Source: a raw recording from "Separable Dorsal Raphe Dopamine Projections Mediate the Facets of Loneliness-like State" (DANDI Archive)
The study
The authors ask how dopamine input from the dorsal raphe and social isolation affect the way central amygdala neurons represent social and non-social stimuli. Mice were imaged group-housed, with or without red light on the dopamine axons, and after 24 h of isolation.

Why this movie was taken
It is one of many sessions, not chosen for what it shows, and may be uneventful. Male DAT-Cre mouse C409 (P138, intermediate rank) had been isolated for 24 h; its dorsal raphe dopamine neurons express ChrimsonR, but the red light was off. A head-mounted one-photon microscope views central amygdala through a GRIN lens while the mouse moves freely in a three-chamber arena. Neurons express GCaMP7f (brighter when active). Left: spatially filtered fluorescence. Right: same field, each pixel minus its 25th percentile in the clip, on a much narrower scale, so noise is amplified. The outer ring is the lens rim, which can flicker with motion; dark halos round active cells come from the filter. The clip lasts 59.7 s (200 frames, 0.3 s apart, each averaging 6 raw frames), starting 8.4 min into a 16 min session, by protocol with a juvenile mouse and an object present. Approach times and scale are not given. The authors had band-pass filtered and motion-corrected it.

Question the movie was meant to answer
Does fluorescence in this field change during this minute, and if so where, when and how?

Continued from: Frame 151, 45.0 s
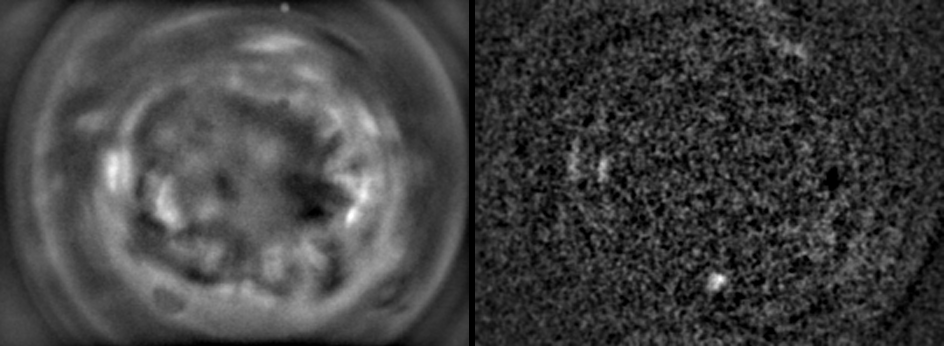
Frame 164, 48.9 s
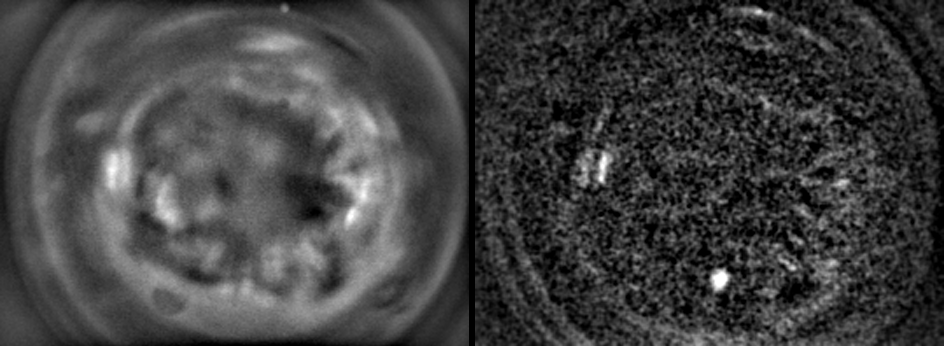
The lower-tissue neuron fires its strongest and longest burst so far. Its signal dims and stretches at 45.6 s, then surges by 46.2 s, stays intense through 46.8-47.7 s, dims slightly at 48.3-48.6 s and is bright and compact again at 48.9 s. The core is at the top of the display range for much of this time, so its true peak may be higher. The surrounding tissue is steady until about 48.6 s and hardly shifts, so movement cannot easily explain a signal held for about 3 s. Calcium kept high that long, despite GCaMP7f's fast fade, suggests repeated spiking rather than one short burst; the dark area beside it is probably the filter halo of a bright cell, since it deepens as the cell peaks. The full fade I was waiting for has not come, but this plateau is stronger evidence. Its elongated shape may include a process or a close neighbour.

The rest of the network does not clearly join in. The left-margin pair is weak through 48.0 s, then brightens from 48.3 s, first on its outer side, with twin bars sharp at 48.9 s. Rim arcs and right-hand streaks by then indicate brain movement, which may also affect the lower cell's last brightening.

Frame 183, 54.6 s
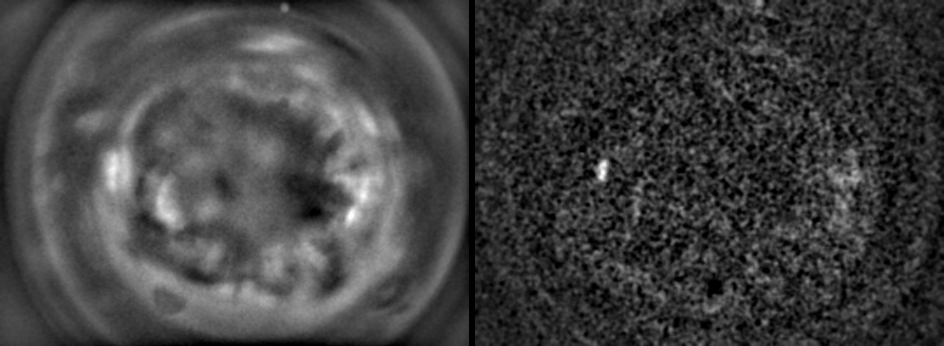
The lower-tissue neuron prolongs its long burst and only then falls silent. Its signal dims at 49.5 s, is strong again at 49.8-50.4 s, nearly drops out for one frame at 50.7 s and returns by 51.0 s. It stays bright to 52.2 s, falls by half at 52.5 s, lingers weakly to 53.1 s and is near rest by 54.0 s. Repeated recovery after such brief dips suggests renewed spiking, although rim light and right-hand fragments show that movement distorts parts of 51.6-52.8 s. The final decline over about 1.5 s is the fade I was waiting for and fits calcium clearance. The site is dark at 54.6 s with the field steady. In a cell active this often, the 25th-percentile baseline may sit above resting calcium, so this dark spot may simply mean rest.

The right-hand tissue flares from 50.4 s, is broad by 50.7-51.0 s, fragments during movement and largely fades by 53.7 s. The left inner bar, already bright from 48.9 s, strengthens at 50.1 s, just before the flare, so a focus change reaching both margins is likelier than joint recruitment. That bar outlasts the flare, shrinking but staying bright at 54.6 s, so sustained calcium in a left-margin cell may contribute.

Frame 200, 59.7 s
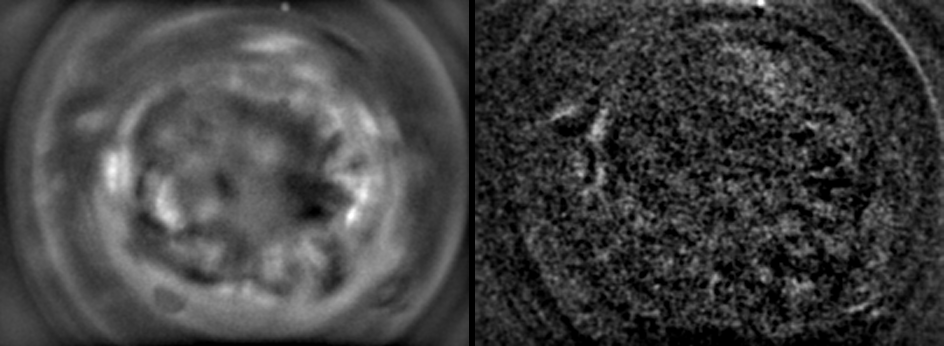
The lower-tissue neuron fires one more short burst before the minute ends, while the rest of the network stays mostly quiet. After resting near or below baseline, its site brightens at 57.0 s, forms a compact, bright spot at 57.3 s, dims and spreads at 57.6 s and is gone by 57.9 s. The lens rim is dark and the tissue steady, so this brief rise and fall fits a few spikes and rapid calcium clearance. At 58.2-58.8 s the site is below baseline again, probably at rest.

The upper-right margin brightens sharply by 56.1-56.4 s, spreads and dims at 57.0 s, and is largely gone by 58.8 s. That time course could suit calcium in sustained activity, but the signal is a long arc following the tissue edge. The left-margin bar splits into two spots as it appears, and a weak lower-right arc joins them, so a focus or tissue shift is likelier than shared firing. The left bar had already dimmed by 55.5 s, so residual calcium there remains possible.

At 59.7 s, paired bright and dark fragments and a lit rim indicate brain movement. Across the clip, the lower-tissue neuron gives the strongest evidence of activity; what drove it, including the juvenile, cannot be told.

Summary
Central amygdala neurons are mostly GABAergic: they inhibit one another and project to brainstem and hypothalamic targets that control arousal, defence and approach. Spiking lets calcium in, so GCaMP7f brightens quickly; its signal halves in roughly 0.1-0.3 s after brief activity in other neurons [PMC12045362, PMC10060165] and stays up only if firing continues. In this isolated mouse, with the red light off, the network stayed mostly quiet.

One lower-tissue neuron, or a tight pair, was the main exception. It rested at 7.2-8.4 s, then was active on and off from about 9 s: clearly at 13.5-14.1, 15.9, 17.4-18.3, 19.5-22.8, 25.8-27.0 and 28.8-36.3 s, with a brief event at 42.9-43.2 s. Its strongest signal grew from 44.7 s, stayed high from about 46 to 52 s apart from brief dips, and faded by 54 s. A last short burst came at 57.0-57.6 s.

A cell or cluster at the outer right-hand edge probably fired from 15.6-15.9 s, fading to a low level by 21.0 s. The left-margin patch brightened at 24.6-26.4, 33.3-36, 39.6-43.8 and 48.9-54.6 s; calcium or a focus change could do this. Many other margin changes, including those at 9.0, 32.1 and 59.7 s, look like brain movement or focus shifts.

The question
Partly answered. Fluorescence does change, mostly at a few small sites rather than across the network. The clearest neuronal change is in the lower tissue, where the signal brightens within 0.3-1 s and either vanishes within about 0.6 s or is held for seconds. The frames at 34.5-36.3, 42.9-43.5, 46.2-48.3 and 57.0-57.9 s show it best, because much of the field is then steady. The same mouse's group-housed session shows a signal of the same tailed shape at the matching place, so it is a lasting feature of this tissue and not a one-off artefact. The outer right-hand signal at 15.9-21.0 s and the left-margin signal at 39.6-43.8 s are probable but less secure, since both lie on or beside bright standing tissue. Sideways displacement is far too small to produce either, but focus is not controlled. Paired bright and dark fragments with a lit rim, as at 59.7 s, mainly show movement. Without approach times, no change can be tied to the juvenile, object, isolation or dopamine.

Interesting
First, the lower-tissue neuron moves from short events to raised activity lasting about 6 s, broken by brief dips, then rests and fires once more. This could reflect sustained input or a change in firing mode. I am fairly sure of the sustained signal, less so of its cause or of whether each brief dip is real. Extracting its trace with motion regressed out and aligning it to behaviour would test this; slice recordings could examine firing mode.

Second, the rest of the network does not clearly join that period. Sparse recruitment, perhaps maintained by mutual inhibition, is possible, but out-of-focus or unlabelled cells could be missed. My confidence is low. Correlating traces across the whole session, then blocking local GABA release, would test it.

Third, the left-margin patch brightens as two adjacent lobes at 39.9-43.8 s, the outer one peaking about a second later, and at other times together with a second standing patch or the right-hand tissue. The lobes could be neighbours sharing input or one cell and its process, while the shared brightening hints at focus. My confidence is low. Cell segmentation, head accelerometry and two-photon imaging could separate these possibilities.

